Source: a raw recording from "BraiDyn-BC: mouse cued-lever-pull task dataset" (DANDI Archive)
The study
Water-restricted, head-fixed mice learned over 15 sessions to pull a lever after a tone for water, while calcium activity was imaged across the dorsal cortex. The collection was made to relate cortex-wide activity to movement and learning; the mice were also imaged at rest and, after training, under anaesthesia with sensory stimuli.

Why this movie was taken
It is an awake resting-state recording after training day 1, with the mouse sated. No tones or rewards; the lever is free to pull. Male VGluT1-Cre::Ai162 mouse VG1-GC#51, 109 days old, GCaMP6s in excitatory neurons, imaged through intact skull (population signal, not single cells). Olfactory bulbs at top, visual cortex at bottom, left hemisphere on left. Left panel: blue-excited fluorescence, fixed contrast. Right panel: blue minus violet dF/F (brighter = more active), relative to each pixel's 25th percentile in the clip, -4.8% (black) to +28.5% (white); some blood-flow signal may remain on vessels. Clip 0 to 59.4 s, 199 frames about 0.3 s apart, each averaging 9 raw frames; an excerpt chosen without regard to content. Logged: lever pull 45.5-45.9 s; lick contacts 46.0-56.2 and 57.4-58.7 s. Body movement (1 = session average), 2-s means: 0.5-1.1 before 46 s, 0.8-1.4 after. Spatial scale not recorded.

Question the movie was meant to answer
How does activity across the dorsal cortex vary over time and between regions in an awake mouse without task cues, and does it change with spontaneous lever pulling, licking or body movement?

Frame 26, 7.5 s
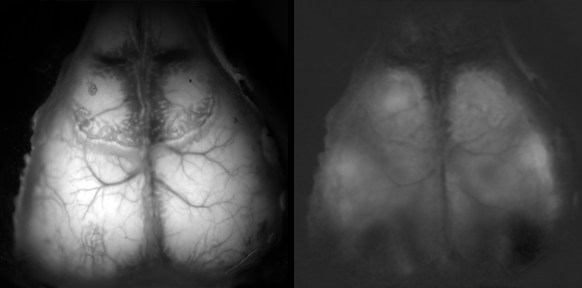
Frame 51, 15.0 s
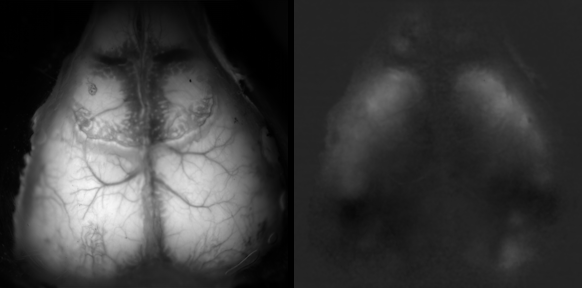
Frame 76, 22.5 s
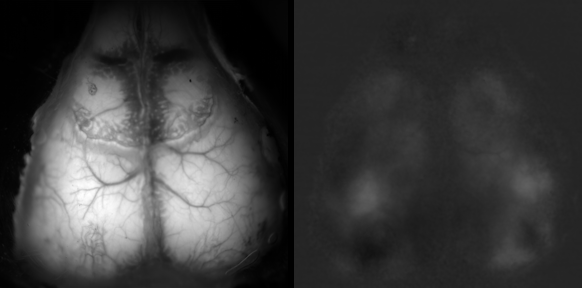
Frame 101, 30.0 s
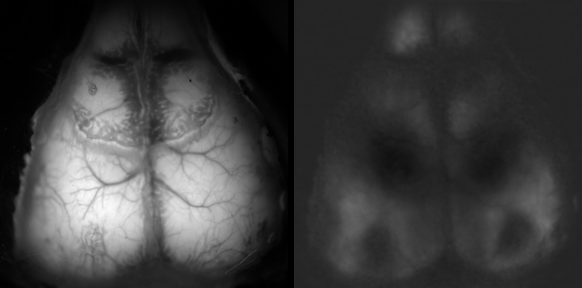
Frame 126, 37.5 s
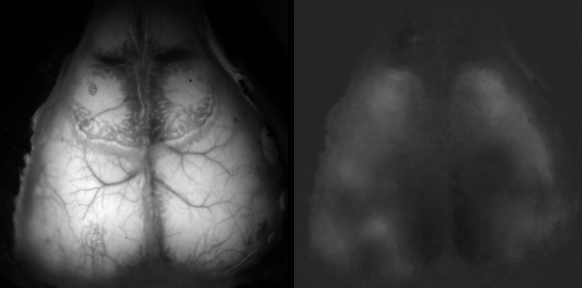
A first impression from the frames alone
Anterolateral sensorimotor cortex often activates 0.3-0.6 s before the whole cortex surges. Several surges follow an anterolateral rise while medial or posterior cortex is still low: 7.5 s before 7.8 s, 9.9 s (weak) before 10.2 s, 26.4 s before 27.0 s, 33.9 s before 34.5 s, and 37.2-37.5 s before 37.8 s. The notes list these as isolated frontal events and do not link them to the surges. The surges may therefore start in or near orofacial or forelimb cortex and then spread, or a small face or limb movement may come first. The precursor is not universal, because left visual cortex leads at 31.5 s. It is not sufficient either, because the anterolateral rise at 14.4-15.0 s ends in a dip. The cause is inference.

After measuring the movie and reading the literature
Frontal flashes not shown to precede cortical surges
In one minute from a quietly resting mouse, the front-side cortex often lit up on its own, and although a few flashes came just before the whole cortex lit up, 3 of 15 such flashes did so, which is no more than chance in this short, 0.3-second-resolution clip.

Three of 15 isolated anterolateral (AL) flashes were followed by a cortex-wide surge within 0.6 s, against a base rate of 25%; 3 of 14 surges had one before them, where chance gives 3.7. The decisive tests, onset order at 30 Hz and alignment to face and forelimb video, could not be run. So what is rejected is the claim that AL 'often' leads, as seen in this clip; cause and mechanism are untested.

The five moments listed by the first reader are real. At 26.4 s AL stood at 7.2% while retrosplenial and visual cortex were near -2%, and blue-only fluorescence agrees. In two of the five, AL fell back before the surge, so those are separate flashes.

Counted over 16 surges, AL-minus-posterior activity before onset was not above quiet frames (1.98 against 2.21, p=0.58). Other nulls move the comparison slightly but none reaches significance (p=0.21-0.58). Half-rise times show no regional order. A lead in every surge would have been detected, and a 5% flash before 12 of 16 surges probably so (power 0.89), but not one before 5 of 16 (0.28). A minority precursor is open.

Several measurements point the other way. Cross-correlation gives AL a lead of 0.02-0.03 s here, with asymmetry p=0.04-0.06; it comes mostly from falls, not rises. A second resting mouse shows AL rising first in 17-18 of 24 surges, by mean 0.06-0.08 s. Three awake movies pass a looser null but not the matched two-frame test at the lower threshold. Under anaesthesia in the same mouse 8 of 11 AL events preceded a surge (base 33%), in one clip with stimuli.

The simplest reading is that AL fluctuates strongly at rest and some flashes fall near surges by chance. AL's SD falls from 5.07 to 2.18 during licking, though frame-to-frame variability falls everywhere, visual cortex included. The nearest paper, PMC10592480, reports high resting variance of anterior lateral frontal cortex that falls in locomotion; nothing established here is new beyond it.

Processing: projection through intact skull gives population signal only. Averaging nine frames into 0.3 s could hide or distort a short order, and a one-minute excerpt gives few surges; picking five cases from it could itself create the impression. Subtraction did not. Whether the surges are normal or of the GCaMP6-line kind (PMC5604087) cannot be decided here; the authors state they saw no aberrant events.

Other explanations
1) A real AL precursor in a minority of surges, or a lead of tens of ms: about 15%. For: cross-correlation lead 0.02-0.03 s over BC/RSC/V in main and 0.02-0.06 s in other2, bootstrap intervals above zero; lag asymmetry in main p=0.060 (V) and 0.038 (RSC), other2 p=0.005 and 0.022, other4 V p<0.001; other2 rises. Against: in main the per-surge rise lead is absent (medians 0.007-0.028 s; p=0.16-0.42); rises-only cross-correlation gives 0.004-0.010 s against 0.027-0.073 s for falls, so the main lag is mostly decay shape; other5 V asymmetry is reversed (-0.33).
2) An unlogged small face or limb movement fires AL and then the cortex: about 8%, untested (no video). For: task and other2 surges cluster at lever pulls. Against: other2 precursor is as large far from pulls (3.54, n=7) as near (3.38, n=14); logged body movement in main is only 0.5-1.1 before 46 s.
3) Drowsy slow waves starting anteriorly: about 5%. For: other6 (anaesthetised) 8/11, V lag 0.38 s. Against: its lag asymmetry is p=0.06 (V) and 0.13 (RSC), one clip with stimuli; not shown awake.
4) GCaMP6-line epileptiform events: a question about what the surges are, not their order. For: brief, about 10% dF/F, bilateral, and such events are most frequent anterolaterally (PMC5604087). Against: authors report none in their animals. Undecided without LFP and full-rate data.
5) Processing: under 2% for the frames themselves (blue-only agrees).

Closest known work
Nearest: PMC10592480 (passages opened). Same: awake head-fixed wide-field calcium imaging, large anterior lateral frontal fluctuations at rest, desynchronised from posterior cortex and reduced in locomotion. Differs: Thy1-jRGECO1a, locomotion and not licking; no event-by-event onset order in passages read. What is left as new here: nothing established.
PMC5604087 (passages opened): bilateral, anterolateral epileptiform events in GCaMP6 lines; not about precursors.
PMC5401891 (passages opened): global wave motifs with somatosensory and visual sources whose mix shifts toward waking; voltage indicator, anaesthesia to sedation.
PMC10991327 (passages opened): standing and travelling waves in glutamatergic neurons.
PMC10015011 (passages opened): more local sources and sinks awake.
PMC7189682 (passages opened): slow-wave origins under ketamine; origin location not reached.
PMC9722264 (abstract only): cortical states.

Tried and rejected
Surge onset with and without AL; prominence 5 and 7 (3 and 4 under anaesthesia); nulls from quiet frames, quiet frames away from surges, circular shifts and activity-matched frames; AL-event thresholds 2, 3, 4%; posterior-first test (main p=0.36-0.43, so no reverse order either); pixel maps; half-rise times; lag asymmetry; bootstrap lags; rise against fall lags; power simulation. The 0.1 s control in main was p=0.004 on the one-frame and p=0.066 on the two-frame statistic. The left visual lead at 31.5 s is real. An earlier draft said visual cortex was unchanged during licking and that a lead of the claimed size would have been seen; both were too strong and are withdrawn. ROIs were placed by eye. P values are uncorrected. Not run because unavailable: full-rate latencies, video alignment, whole 10-minute recordings.

